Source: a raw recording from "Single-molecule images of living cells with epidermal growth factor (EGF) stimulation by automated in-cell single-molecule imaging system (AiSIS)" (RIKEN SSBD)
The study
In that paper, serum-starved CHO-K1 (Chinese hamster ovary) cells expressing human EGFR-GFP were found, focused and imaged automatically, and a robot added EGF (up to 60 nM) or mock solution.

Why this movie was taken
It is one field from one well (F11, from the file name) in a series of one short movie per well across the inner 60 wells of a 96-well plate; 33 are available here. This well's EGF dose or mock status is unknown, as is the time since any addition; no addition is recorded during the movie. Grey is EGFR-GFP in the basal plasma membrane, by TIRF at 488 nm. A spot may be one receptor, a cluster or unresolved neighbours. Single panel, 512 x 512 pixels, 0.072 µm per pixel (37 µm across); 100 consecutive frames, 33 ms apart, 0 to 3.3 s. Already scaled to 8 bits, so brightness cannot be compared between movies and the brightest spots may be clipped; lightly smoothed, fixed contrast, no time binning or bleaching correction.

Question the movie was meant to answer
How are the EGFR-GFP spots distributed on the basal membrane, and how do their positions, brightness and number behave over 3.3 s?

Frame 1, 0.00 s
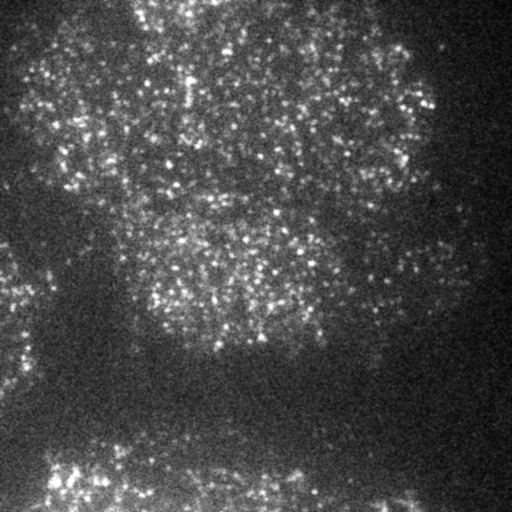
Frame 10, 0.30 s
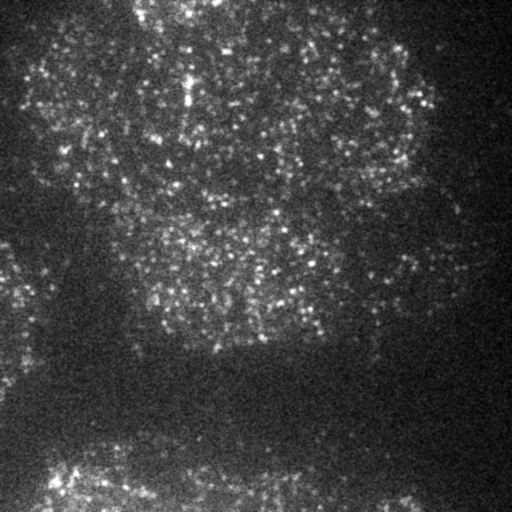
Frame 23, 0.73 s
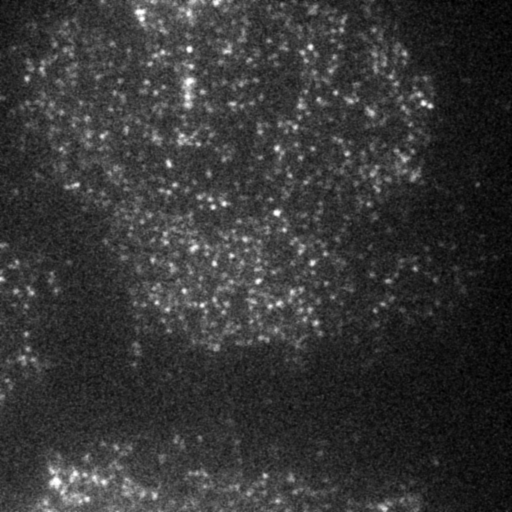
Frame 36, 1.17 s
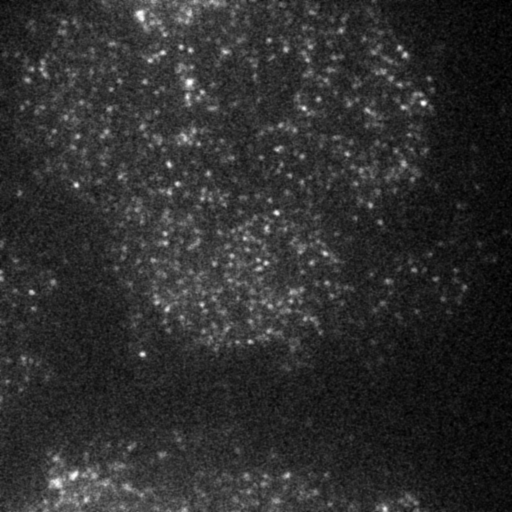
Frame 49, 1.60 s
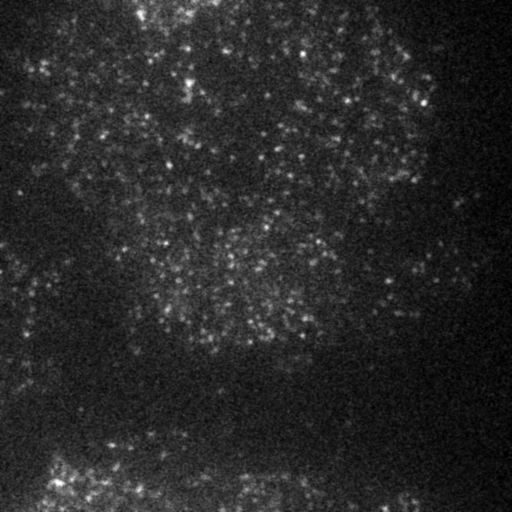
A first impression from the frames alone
Micrometre-sized receptor patches keep their place while the spots inside them rearrange. Seen: both patches contain several neighbouring EGFR-GFP spots whose arrangement changes between frames, yet each patch stays recognisable for about 1 s or more and contrasts with the spot-poor membrane between them. This differs from the notes' two classes of fixed and freely exchanging spots. Inference: receptors may move inside a domain larger than one pit, such as a corral or an area of closer membrane-glass contact. Closer contact would make receptors brighter without confining them.

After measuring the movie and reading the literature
Two receptor-rich patches; one is mostly fixed spots
In one cell, two patches of receptors about 2 micrometres wide are real for the first second or so, but one is mainly nearly fixed spots fading, and only the other mixes fixed and moving spots, with no proof that a fence holds them in.

What could not be tested comes first: there is no membrane dye or depth measurement and no second movie could be opened, so the cause of the lasting patch is unknown. All that follows is two patches in one cell.

EGFR, a growth factor receptor, wanders and pauses in a CHO cell's membrane against glass. The first reader saw two patches that keep their place while the spots inside rearrange. Both patches are there: 2.09 and 1.93 times as bright as their surroundings over the first 1.3 s, without drift. Only one of the two rearranges.

Patch B, above the lower lobe, is mostly nearly fixed spots. Its fine pattern after 1 s correlates at 0.70, above 91% of the cell; 82% of its steps belong to immobile spots; two spots stay for 99-100 frames, though one dim spot wanders. It fades to under half by 1.3 s for every disk size tried.

Patch A, below the streak, mixes fixed and wandering spots, with ordinary pattern stability. Its excess stayed nearly flat for about 1.6 s while its surroundings faded, then vanished by about 2.5 s. The retention is 0.85 to 1.33 depending on disk size and as low as 0.68 off centre. Four of the cell's 12 strongest patches keep at least 0.93, so A is not unique.

Is A fenced? A wall is not needed for a patch to stay visible: a free excess keeps about half after 1 s. A sealed corral keeps 0.68-0.78, because its receptors still bleach; 2-6% of simulated corrals reach 0.97 and none reaches 1.12. The rim-crossing test went partly against my reading. A's 2% exit falls within the planted corral range and below all ten free patches. With fixed spots added, free and corral overlap; A's own value runs from 1.1% to 7.4% as its centre shifts; it is not extreme for this cell. A corral fed by new receptors is therefore possible, not shown.

Closer glass contact would brighten single spots. Isolated spots in A did not brighten while its contrast rose, but the planted contact controls overlap with the free ones. A raised floor between spots, a joined arc (by eye) and the streak's line suggest a fold or membrane just beneath, as inference. Smoothing could merge neighbours into the arc but cannot make the patch.

The source passages report cell averages and 264 nm confinement. The nearest paper opened shows GPI patterns in CHO-K1 without altered mobility. A membrane dye or variable-angle TIRF would settle A.

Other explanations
1. Lateral corral, perhaps with supply of receptors (about 20% for A). For: planted controls with the same kind of tracker. In A 2.0% of rim steps leave (100 steps), inside the planted corral range (1.4-7.6%, 10 runs) and below all 10 free runs (4.0-15.6%). Against: those plants added mobile receptors only. When 40-70% of the added receptors were fixed, as A needs, free and corral overlapped: 2% or less in 2 of 80 free and 19 of 80 corral runs. A itself gives 1.1-7.4% when its centre shifts by 1-2 px. Among this cell's own positions A's exit is at the 13th-40th percentile (6th-21st for non-immobile spots), entry is not consistently reduced (18th-88th), and step size is ordinary. A sealed corral's receptors still bleach: retention of 0.97 or more in 2-6% of runs, 1.12 in 0 of 800.
2. Free diffusion of a chance excess (about 15%). For: median retention 0.48-0.55 shows a wall is not needed for a patch to remain visible; a track-shuffling null gave as many or more clumps, though it overclumps because shuffled spots may overlap. Against: retention of 0.97 in 0-2% of runs; rendered independent-spot movies reached a highest ratio of 1.90 in 16 runs.
3. A cluster of fixed spots for A too (about 10%). Retention 0.97 in 4-11% of runs, 1.12 in about 1%. Against: wandering tracks, ordinary pattern stability.
4. Closer glass contact alone (about 15%; also one form of the best explanation). For: simulated contact retention -0.39 to 1.27. Against: isolated-spot brightness in/out 1.2, 1.0, 0.8 while patch contrast rose from 1.77 to 2.55. The test is weak: the real ratio 1.27 lies near free 1.32 and at the edge of contact 1.28-2.25.
5. Drift, splicing, averaging or display: drift and splicing excluded. 8-bit clipping touches at most 213 pixels of the frame, early on. Smoothing of 0.8 px cannot make a 26 px patch but can merge neighbours into the arc. Fixed thresholds and 10-frame means affect counts.

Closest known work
Nearest: PMC13113970 (passages read): in CHO-K1 cells GFP-GPI shows actin-aligned patterns in TIRF while diffusion stays uniform, with vesicles tested as an artefact. Same cell line and the same separation of pattern from mobility; differs in probe (lipid-anchored) and shape (fibres). What is left as new is only that two EGFR-GFP patches of about 2 µm occur in one cell.
PMC3314600 (passages read): EGFR-enriched domains of 60-250 nm; much smaller, A431 cells.
PMC10170156 (passages read): EGFR confined by tetraspanin domains of 100-200 nm; says its 1-2.5 µm radii likely reflect technical limits.
PMC4361759 (passages read): T-cell contact spots of about 0.4 µm fluctuate in TIRF within seconds by vertical motion; same optical rival, other cell.
PMC5691105 (abstract only): GPI-anchored receptors immobilised for a few seconds.

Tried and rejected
Track-shuffling null overclumps, kept as a caution. First simulations were too dim and were recalibrated by hand, still only roughly. Spot-brightness test for contact: planted controls overlap, so weak. Rim-crossing test, now run on planted cases: separates mobile-only corrals from free patches but not when fixed spots are present. My earlier reading that no simulated corral reaches A's retention held only for the value 1.12; at 0.97, an equally fair placement, 2-6% do. In the full-image simulation planted corral retention was 0.53 (0.44-0.73) against free 0.42 (0.10-0.52).

